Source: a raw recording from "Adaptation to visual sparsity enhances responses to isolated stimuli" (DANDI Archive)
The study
The authors ask whether and how neurons of the Drosophila visual motion pathways adapt to stimulus sparsity, that is, whether contrast changes are rare and isolated or dense. Labelled optic-lobe neurons of living, head-fixed flies are imaged by two-photon microscopy while the fly views light and dark patterns.

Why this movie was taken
It is one of many recordings covering several ON- and OFF-pathway cell types, and was not chosen for what it shows. Here Tm1 neurons (OFF-pathway medulla cells) express GCaMP6f (brighter = more calcium) in a female aged 2-7 days (w+; R41G07AD, UAS-GC6f; R74G01DBD/+). One optical plane. Top: background-subtracted fluorescence, gamma 0.8. Bottom: difference from each pixel's median in this clip (grey none, white brighter, black dimmer). Clip 0-59.69 s, the first minute of a 15 min recording; 195 frames, each averaging 4 raw frames, about 0.31 s apart at the stated 13 frames/s (the file also carries a conflicting rate of 3). Smoothed and enlarged 2x; motion and bleaching not further corrected. Stimulus identity and times, spatial scale and orientation are not recorded. Speckle is photon noise; paired black and white edges may be tissue motion, and faint stripes stray stimulus light.

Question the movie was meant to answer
Does calcium in Tm1 neurons change during visual stimulation, and if so where, when and in which direction?

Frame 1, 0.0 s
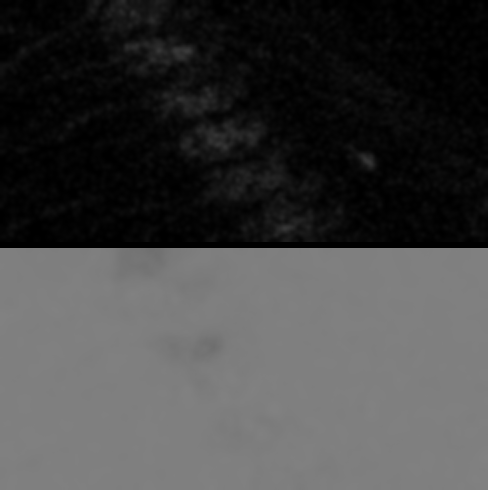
Tm1 neurons form a repeating array, one cell per visual column, so each samples one small patch of the fly's visual field. Known from other work: photoreceptors drive the lamina cell L2, which excites Tm1. Tm1 takes input in the outer medulla and carries the signal to the first lobula layer, where its cholinergic terminals help T5 neurons compute the motion of dark edges. Tm1 therefore typically depolarizes when light dims, and calcium entering through voltage-gated channels brightens GCaMP6f. The experiment asks how such signals depend on whether contrast changes are rare or dense.

Here Tm1 neurites form a slanting row of patches separated by dark gaps, probably the arbors or terminals of neighbouring columns cut by one plane. Faint fibres running toward the row from one side are probably axons. Whether this layer lies in the medulla or lobula cannot be settled from this frame, and the isolated spot on the far side of the row is unidentified.

For now the array is quiet: GCaMP6f is dim in every patch, and no patch rises clearly above its median. The patch at the top end of the row and the third one down sit somewhat below theirs, suggesting that these columns hold more calcium at other times in this minute.

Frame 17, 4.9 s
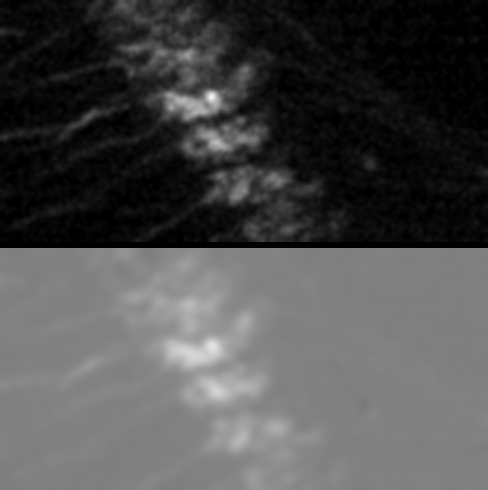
Tm1 cells are now being excited column by column, then nearly together. Calcium rises first on the near side of the third patch and in the fibre leading toward it (0.6 s), and the fourth patch overtakes it by 0.9 s. Both climb to about 2.2 s; the third then stays high to 3.4 s while the fourth falls. By 4.3 s the array has almost lapsed to rest, with only the third still clearly active, before GCaMP6f climbs abruptly from 4.6 s and is up in nearly every patch by 4.9 s, including the top end.

The staggered timing fits columns receiving separate local dimming steps through L2, and the broad rise may follow darkening across many columns, though stimulus times are unknown. Falling signal probably reflects weaker drive and calcium clearance. Stray light is unlikely, because the gaps stay dark; so is motion, because neighbours change independently.

Two fibres lead to the third patch with different timing: one lights at 0.6-1.8 s and again at 4.9 s, the other, entering its lower edge, at 2.2-3.4 s when the patch is brightest. The second is probably that cell's axon and the first another Tm1 cell. Faint fibres beyond the row also brighten a little at 1.5-1.8 s and 4.9 s, so labelled processes leave on both sides, which weakly favours medulla arbors over lobula terminals. The isolated spot does not join in.

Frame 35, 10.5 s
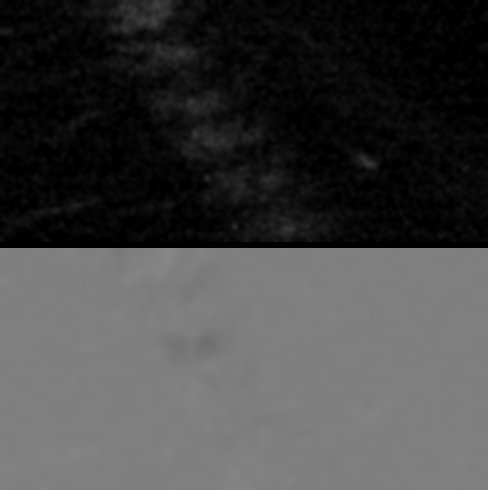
Tm1 neurons pass through strong, column-by-column excitation and then fall nearly silent. After the broad rise, calcium climbs further in the second, fourth and fifth patches by 5.8 s. The fifth is already falling at 6.5 s, when the second and fourth are strongest and the sixth has risen. The second to fourth patches dip together at 7.1 s and partly rebound at 7.7 s, most clearly in the third. At 8.6 s the third is still active as its neighbours fade, and the sixth outlasts it. The top-end patch runs against the trend, climbing slowly to its own peak at 9.5 s, when it alone stands clearly above its median; by 10.5 s it too has nearly returned.

Separate peaks in adjoining columns again fit local L2 drive. The decline of the other columns over about two seconds suggests that dark input ended or the scene brightened, while the top-end column's late peak suggests that its own dark input came or stayed later; adaptation to a persisting stimulus cannot be excluded. The third patch's slight deficit at 10.5 s need not mean inhibition, since its frequent activity raises its median.

Fibres entering the fourth and fifth patches brighten with them, strengthening the axon reading. The isolated spot persists while the array goes quiet, so it does not follow these columns.

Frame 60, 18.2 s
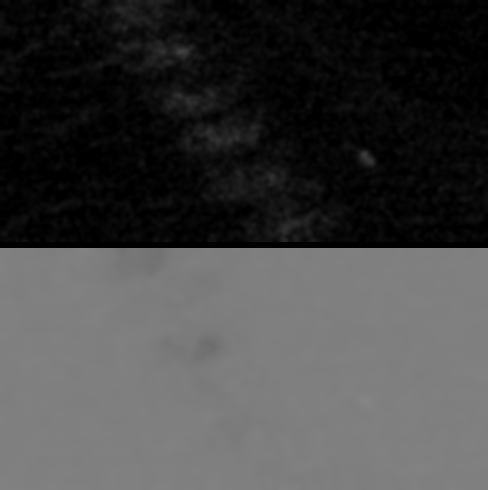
Tm1 cells stay near rest for most of this interval, apart from one weak excitation that passes up the row and is strongest and longest at the top end. Calcium begins to rise on the far side of the sixth patch at 12.9-13.2 s. The third, fourth and fifth lift slightly above rest at 13.2 s, the second at 13.5 s, and the top-end patch builds from 13.5 s to a peak at 14.5 s. The lower columns are back at rest by about 13.8 s, and the top end by 15.4 s, with a small flicker at 16.0 s. The fibre leading toward the third patch brightens at 13.5-13.8 s, so at least one cell there takes part.

This order fits a faint or small dark feature crossing the columns and reaching each through L2, with more or longer drive at the top end, though spontaneous activity is possible. It also shows that the array can still respond, so the quiet probably reflects scarce dark input more than fatigue; adaptation remains possible. By 18.2 s the top-end and third patches again sit below median, a low-calcium resting state that need not mean inhibition.

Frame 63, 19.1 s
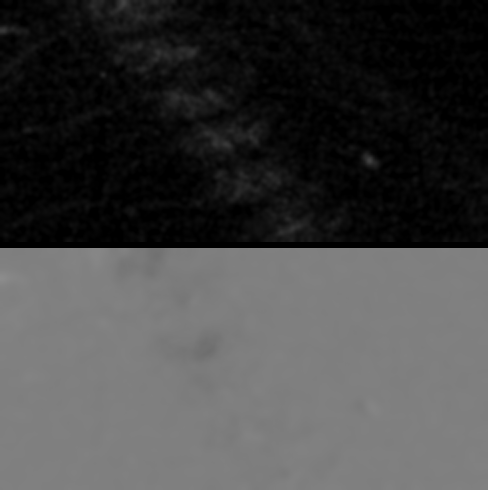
Tm1 cells remain in the low-calcium resting state. The top-end and third patches stay slightly below their medians throughout, and no column shows a sustained rise. A steady floor for this long fits terminals receiving little dark-driven excitation from L2, with cytosolic calcium already cleared to baseline. It does not distinguish an absent stimulus from one that these columns do not respond to.

One possible exception is a short stretch of fibre, far out on the axon side of the top-end patch, that brightens only at 19.1 s. It could be the start of calcium entry in a Tm1 axon, but no patch clearly brightens with it. The isolated spot gains paired dark and bright edges at the same moment, so the tissue has probably shifted slightly and may have carried the fibre into the plane. The small changes of texture within the patches are likewise too weak to count as responses.

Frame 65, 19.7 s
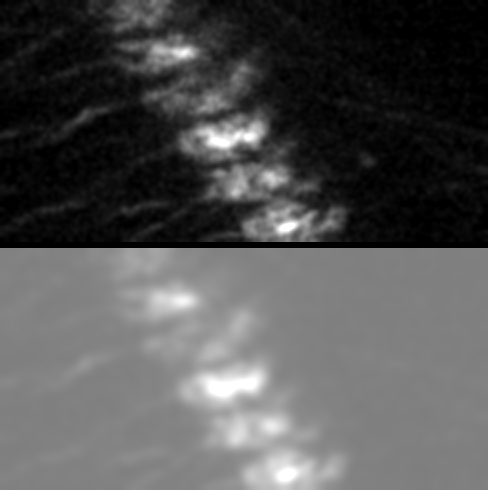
Tm1 cells break their silence with a wave of calcium that runs down the row, crossing six columns in roughly 0.3 s and at most 0.6 s at the stated frame rate. At 19.4 s GCaMP6f is strongest in the top-end and second patches, weaker in the third to fifth, and still near rest in the sixth. By 19.7 s the top-end patch is falling while the fourth to sixth rise sharply. Such ordered timing suggests a dark edge or bar sweeping across the retinotopic array, recruiting L2 and Tm1 in turn; simultaneous darkening would not by itself explain it. The lower columns' strong response makes lasting fatigue an unlikely cause of their earlier quiet.

The far-out fibre that lit alone at 19.1 s is brighter still at 19.4 s and has faded by 19.7 s, one step ahead of the row. It therefore probably carries calcium of its own rather than showing tissue shift, and may belong to a column just beyond the top end that the wave reached first. Faint fibres also light beyond the row, which favours medulla arbors whose axons continue onward.

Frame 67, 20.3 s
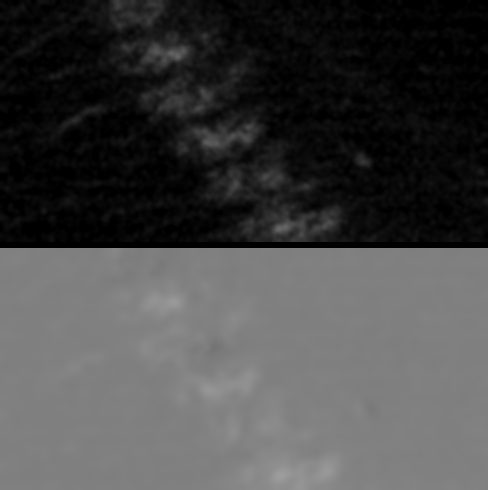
Tm1 cells now end their response almost as abruptly as it began. GCaMP6f drops in all the lower columns by 20.0 s, and by 20.3 s only the second and the fourth to sixth patches stay modestly above their medians, while the top-end patch is back at its own. Calcium entry has therefore probably fallen sharply, leaving pumps and buffers to clear what remains. Either the dark stimulus passed, or Tm1's response to it is itself transient, as other work on these cells suggests.

The sixth column, the last recruited, keeps the strongest signal at 20.0 s, more than half of its peak and most on its far side, whereas the columns above have fallen to about a third or somewhat more of theirs. The offset thus follows the order of the sweep, most clearly at its lower end, although a brief darkening with staggered responses remains possible.

Most fibres on both sides of the row fade with the patches, as expected if they belong to the same cells. The isolated spot's paired edges suggest slight tissue shift, which probably explains the small deficit within the third patch.

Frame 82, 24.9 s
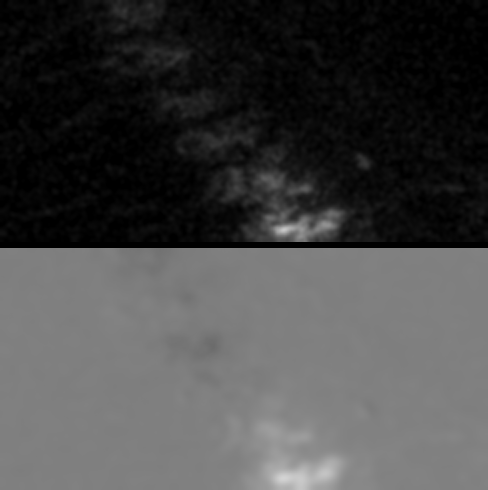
Tm1 cells pass from a last upper-column response through about two seconds of quiet into strong, local excitation at the opposite end of the row. At 20.6-21.2 s calcium rises again in the top-end to third patches while the lower three fall toward rest. The top-end patch peaks at 21.5 s, and by 21.8 s only it stays clearly raised; from 22.8 to 24.6 s no column is active. This retreat toward the top could reflect a dark feature moving back along the array, or separate local dimmings.

By 24.9 s GCaMP6f is bright in the sixth patch and moderately raised in the fifth, mainly on the side facing away from the near-side axons. The top-end and third patches stay slightly below median, which fits local L2 drive better than full-field darkening. A faint fibre beyond the row also appears, probably a process of an active Tm1 cell, weakly supporting the medulla reading. The isolated spot again does not follow.

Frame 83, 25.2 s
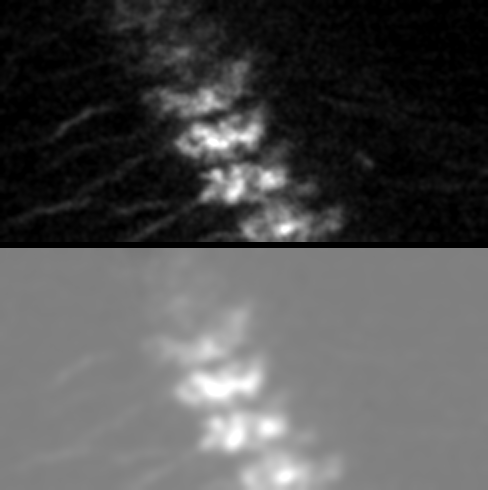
Tm1 excitation has spread from the lower end of the row into its middle within one frame, about 0.3 s. GCaMP6f jumps from near rest to strong in the third and fourth patches and climbs steeply in the fifth, while the second rises only weakly and the top-end patch stays near median. The purely local drive inferred at 24.9 s was therefore probably the leading edge of a wider response. Its order is opposite to the 19.4-19.7 s wave, which would fit a dark feature crossing the columns the other way, although simultaneous darkening with unequal delays remains possible.

In the sixth patch, calcium falls on the far side while it rises on the axon side. These are probably processes of different Tm1 cells, the first to respond already declining; the isolated spot's slight change means tissue shift may contribute. Several near-side fibres brighten with the middle and lower patches, consistent with calcium entering their axons.

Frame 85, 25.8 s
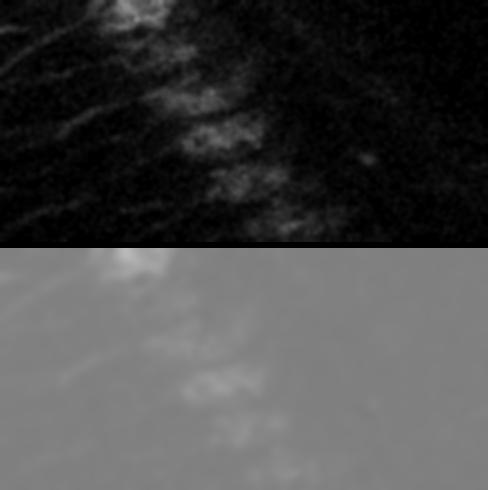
Tm1 excitation now completes its run up the row and dies away behind the front. The top-end patch, near its median at 25.2 s, becomes the brightest by 25.5 s as the second rises modestly and the third holds roughly steady. The fourth to sixth are already falling. By 25.8 s every patch is fading: the top-end one remains highest, the fourth stays modestly raised and the sixth is nearly back to rest.

Calcium thus takes about 0.4-0.6 s to travel from sixth column to first, comparable to the earlier downward wave within the frame interval. Because decline broadly follows the order of onset, a dark feature sweeping back across the columns is now more likely than one simultaneous darkening. The fast fall suggests that each column's L2 drive is brief, or that Tm1 responds transiently.

Fibres leading to the top-end and third patches brighten at 25.5 s and fade with them. The far-out fibre near the top end instead brightens further at 25.8 s as the top-end patch dims. It led the row in the downward wave and trails it in this upward one, as expected if it belongs to a column just beyond the top end; slower calcium clearance in an axon is less likely to explain both.

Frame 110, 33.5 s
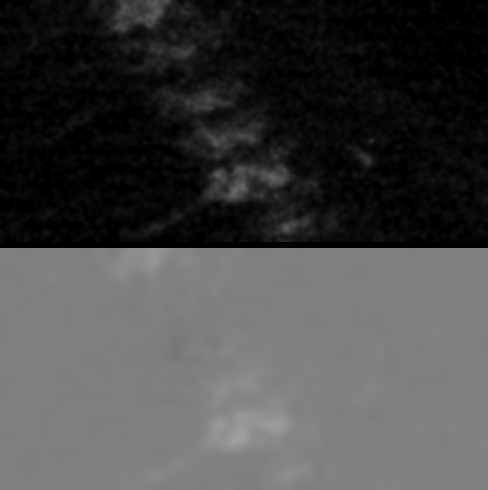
Tm1 cells switch from a travelling wave to independent responses in scattered columns. The top-end patch drops at 26.2 s and is re-excited at 26.5 s, joined by the fifth; both stay raised and peak near 28 s. At 28.3 s these two and the third are active, with the second and fourth between them near median. That mosaic fits separate small dark features driving individual columns through L2 better than a single edge. The fifth then fades only slowly, over more than two seconds, so its drive may be prolonged or repeated rather than brief.

Activity has collapsed by 31.1 s. The fibre leading to the third patch lights first at 31.7 s, and at 32.0 s the third patch jumps. The lower columns respond more weakly, peaking at about 32.3-32.9 s. By 33.5 s the third is back near rest, while the fifth remains active and the top end has recovered. This prompt re-excitation argues against lasting fatigue.

A fibre joining the fifth patch brightens with it at 27.1-29.5 s and again at 33.5 s, so it is probably that cell's axon. At 32.3 s the patch's far side dominates and this fibre is faint, perhaps because another Tm1 cell contributes there.

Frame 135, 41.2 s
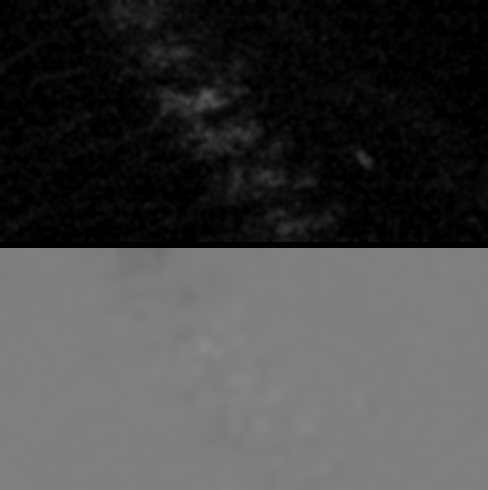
Tm1 cells change from sustained excitation of one column to a weak wave that runs up the row, then settle near rest. The fifth patch and its attached fibre are brighter still at 34.8 s, while the top end fades and the third sits below median. This column has now been raised for about three seconds, probably because L2 drive there is prolonged or repeated. By 36.0 s its calcium has cleared.

Calcium rises in the far side of the sixth patch at 37.5 s, in the fourth and fifth at 37.8 s, and in the top-end and second patches at 38.2 s, together with the top-end fibre. The sixth is already falling as the top responds. The order and the roughly 0.6 s crossing fit a dark feature sweeping upward, as at 24.9-25.5 s, but the smaller calcium rise suggests weaker contrast or a smaller feature. The third patch shows a separate small peak at 39.4 s, so local drive is also present.

A faint fibre beyond the row also lights near 38.5 s, weakly favouring medulla arbors. At 40.0-41.2 s the top end is below median. The third patch alone lifts at 41.2 s, but the isolated spot has dimmed shortly before, so a slight change of focal plane makes this an uncertain response.

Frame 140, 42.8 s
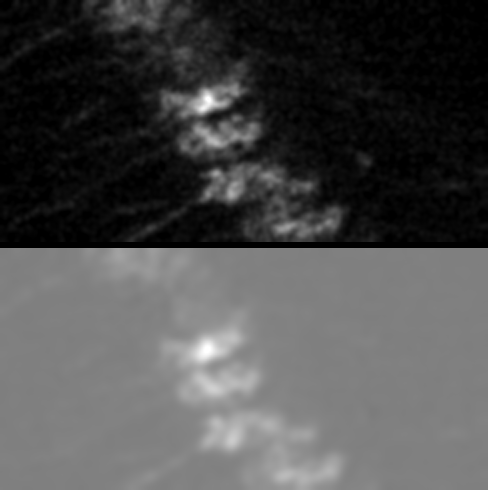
Tm1 cells leave rest and build a broad excitation that recruits columns out of spatial order. All six patches are near rest at 41.5 s. By 41.8 s GCaMP6f is clearly rising in the third, with only slight rises elsewhere, the largest at the top end and in the sixth. The top-end, fifth and sixth follow at 42.2 s, while the fourth, between active neighbours, lags until 42.5 s and jumps only at 42.8 s. The second rises only weakly.

A single edge sweeping along the row would not give this sequence. Separate dark features reaching different columns through L2 fit better, though one broad darkening with unequal response delays is possible. The fifth and sixth climb over about 0.9 s and the third stays high, so calcium entry probably continues rather than ending after one brief pulse.

The fibre joining the fifth patch strengthens with it, again supporting its identity as that cell's axon. The isolated spot does not brighten with the array.

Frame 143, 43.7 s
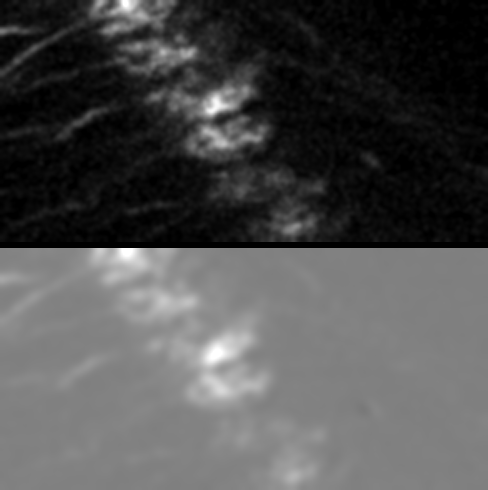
Tm1 excitation shifts up the row: the lower columns decline while the top two are abruptly recruited. Calcium falls steadily in the fifth patch and its attached axon. In the sixth, the far side dims as the axon side brightens through 43.1-43.4 s, then this too fades, again suggesting two cells with different timing. The third and fourth stay strong throughout, while the top-end and second patches jump only at 43.7 s.

The third patch has now been active for nearly two seconds, so calcium entry there is probably sustained or repeated. A broad dark feature moving upward, leaving the lower columns as it reaches the top, would fit this interval, but separate local dimmings remain possible.

Several near-side fibres light with the top columns, as expected for axonal calcium, and faint fibres beyond the row again weakly favour medulla arbors. The isolated spot and the patches shift together slightly, so tissue motion may add to the fibre changes, but it would not readily explain two patches surging while the third and fourth hold steady.

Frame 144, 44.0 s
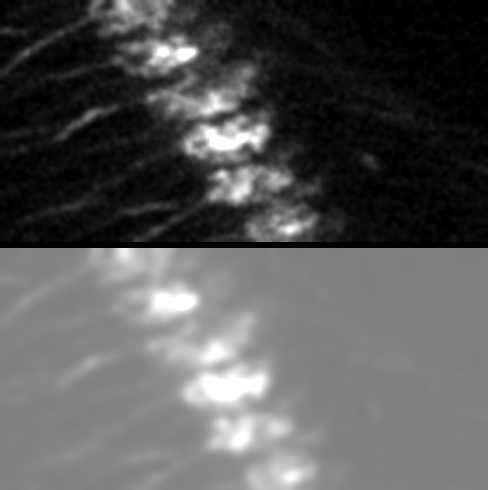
Tm1 cells are excited again across almost the whole row, including the columns that had just been fading. Within one frame, about 0.3 s, GCaMP6f surges in the second and fourth patches. The fifth returns from near rest, the sixth climbs less far, mainly on its near side, and most of the third patch brightens too. The top-end patch, which jumped one frame earlier, has levelled off, its outer part already dimming.

The order therefore runs from the top end at 43.7 s toward the lower columns, like the wave at 19.4-19.7 s. It fits a dark edge or bar sweeping down the row onto columns that were already partly active, recruiting L2 and Tm1 in turn; a broad darkening with unequal delays remains possible.

The fifth column's renewed rise only about a second after its last response shows that it was not lastingly fatigued, and its attached axon lights with it once more. The isolated spot and the patches hold their position between these two frames, so tissue motion is an unlikely cause of the surge.

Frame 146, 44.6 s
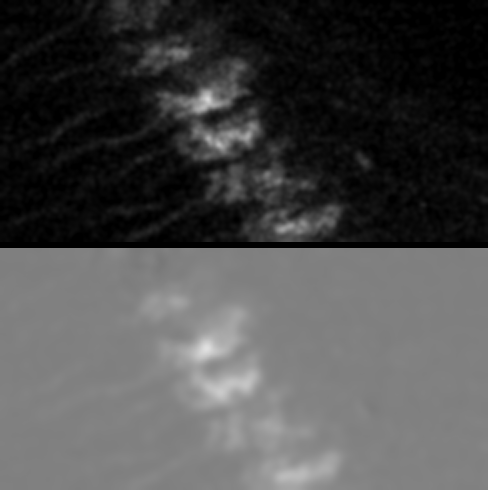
Most Tm1 cells are now shutting down, and they do so from the top of the row downward. By 44.3 s GCaMP6f has fallen to about a third of its level in the top-end and second patches and by roughly a third to two-fifths in the fourth and the near side of the fifth. The fifth's far side has hardly changed, while the sixth climbs to its peak as its far side joins in. By 44.6 s the top end is back near median, the second and fifth are only weakly raised, and the fourth and sixth are fading.

This graded offset, with the sixth column last to peak, fits the end of a dark feature's sweep down the row, with brief L2 drive in each column or a transient Tm1 response and pumps clearing the remaining calcium. The third patch does not follow: it dips at 44.3 s, then partly recovers, which suggests additional local drive there.

As the third recovers, its earlier bright fibre fades and another, entering its lower edge, appears. This supports a second Tm1 cell contributing to that patch, although the tissue has shifted slightly, so motion may have helped bring this fibre into the plane.

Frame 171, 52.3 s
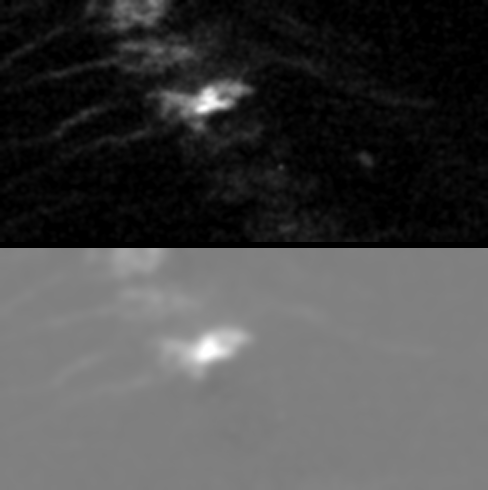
Tm1 cells now split between one column that stays excited and neighbours that respond for shorter times. Calcium climbs again in the second to fifth patches from 44.9 s; the fifth becomes very bright with two attached fibres at 45.8 s, yet is near rest by 47.1 s, and the fourth by 48.0 s. By 48.6 s the third patch is high and only the second is also weakly raised.

A strong wave then runs up the row: at 49.5 s the fifth and sixth are at their peak and the fourth is rising while the top end is still at rest, and by 49.8 s the top-end, second and fourth are bright as the sixth fades. All six columns are thus recruited within about 0.3-0.6 s, which fits a dark edge or bar sweeping upward through L2. By 52.3 s the third dominates, with the top end and second weaker.

The third column stays high throughout, dipping only to about half at 50.2 s. Because its neighbours clear calcium within about 1.3 s, its nearly eight-second elevation probably reflects prolonged or repeated L2 drive rather than slow indicator decay; persistent darkness there or an intrinsic change in that cell could explain it.

A long fibre beyond the row stays brightened for as long as the third patch does, strengthening the medulla-arbor reading and making that column its probable, though not certain, parent.

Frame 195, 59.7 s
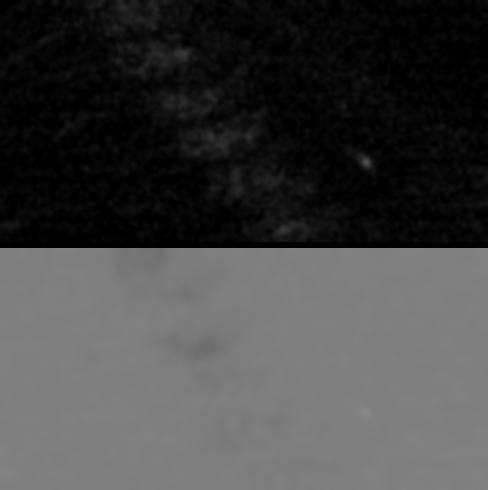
Tm1 cells return to rest, and the third column's long excitation finally ends. By 53.5 s GCaMP6f has fallen steeply there and the top-end and second patches are close to their medians, with a small top-end flicker at 54.5 s. By 54.8 s just a trace remains on the third patch's far side, and at 56.0 s that patch and the top end sit slightly below their medians, as in earlier quiet periods. The near-complete recovery shows that the elevation was reversible, probably ending as L2 drive stopped and pumps cleared the calcium. It cannot separate a stimulus that ended from adaptation to one that persisted.

The upper columns then respond once more, weakly and briefly. At 56.3-56.6 s calcium rises in the top-end, second and third patches, roughly doubling above rest, and most strongly in the fibre leading toward the third; the lower three columns stay silent. By 57.5 s it has cleared. A small or faint dark feature reaching only the upper columns would fit, and it shows that these cells remain excitable after the long activation. The array is quiet from then to the end.

The long fibre beyond the row fades with the third patch, so it probably belongs to that column. The isolated spot persists while the array falls silent.

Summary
Tm1 neurons sample the visual field column by column. Known from other work: L2 supplies them [PMC6338461] and excites them when light dims, they respond to dark but not bright bars [PMC8371135], and they carry this OFF signal to T5. Here GCaMP6f reports calcium in six neighbouring columns, probably medulla arbors because labelled fibres light on both sides of the row, though the layer is unproven. The array starts quiet, then responds locally and broadly at 0.6-9.5 s. It rests until 19.1 s, apart from a weak upward-moving event at 12.9-14.5 s that lingers at the top end. Calcium runs down the row at 19.4-19.7 s and up it at 24.9-25.5 s. Scattered responses follow, then a weak upward wave at 37.5-38.2 s and a broad multi-phase excitation from 41.8 s that includes a downward wave at 43.7-44.3 s. The third column stays high from about 42 to 53 s, while another upward wave crosses it at 49.5-49.8 s. Activity clears by 56 s except for a brief, weak upper-column response at 56.3-56.9 s. Prompt re-excitation argues against lasting fatigue, and the similar floors at 0.0, 19.1 and 59.7 s show that excitation was reversible. Local L2 drive probably shapes this pattern, but it was not measured. All times assume 13 frames/s; at 3 they would be over four times longer.

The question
The movie answers this partly. Calcium clearly changes in Tm1 patches and several fibres, and the clear changes are rises from rest, up to roughly tenfold, followed by recovery. The strongest evidence is the contrast between quiet frames (0.0, 19.1, 59.7 s) and active ones (25.5, 44.0 s), plus the ordered waves in both directions. Columns respond separately, while the gaps stay dark and the isolated spot does not follow, so motion or stray light is an unlikely cause. Dips below median in the top-end and third patches are the resting level of frequently active columns, not demonstrated inhibition. Ordered waves recurring at similar spacing are what visual stimulation would produce. Without stimulus times, however, the movie cannot prove that stimulation caused the rises, test OFF selectivity, or reveal adaptation to sparsity.

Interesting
1. Calcium repeatedly crossed six columns in about 0.3-0.6 s, down the row at 19.4-19.7 and 43.7-44.3 s and up it at 24.9-25.5, 37.5-38.2 and 49.5-49.8 s. These waves and the weaker events near 13, 32 and 56 s begin about six seconds apart. This could reflect dark features moving across the retinotopic array on a schedule. The order is fairly certain, the rhythm moderately so, the cause is not. Another fly's Tm1 recording from the dataset shows similar waves in both directions. Aligning the recording to the stimulus and mapping each column's receptive field would test it.

2. The third column stayed high from about 42 to 53 s, never falling near rest, while neighbours rose and fell. Sustained or repeated L2 drive, or a cell-specific property, could explain this; I am fairly confident of the difference. Repeating identical local dimming in each column, with L2 imaged too, would separate these.

3. Parts of one patch followed different timing: the third patch's far side dominates at 43.7 s but not at 25.8 s, and the sixth patch's two sides diverge at 25.2 s, when the tissue hardly moved. Two fibres lead to the third patch and brighten at different times, which favours overlapping Tm1 cells over compartments within one cell; confidence is moderate at best, because the tissue shifts slightly in some frames. Sparse labelling with volumetric, motion-corrected imaging would decide.

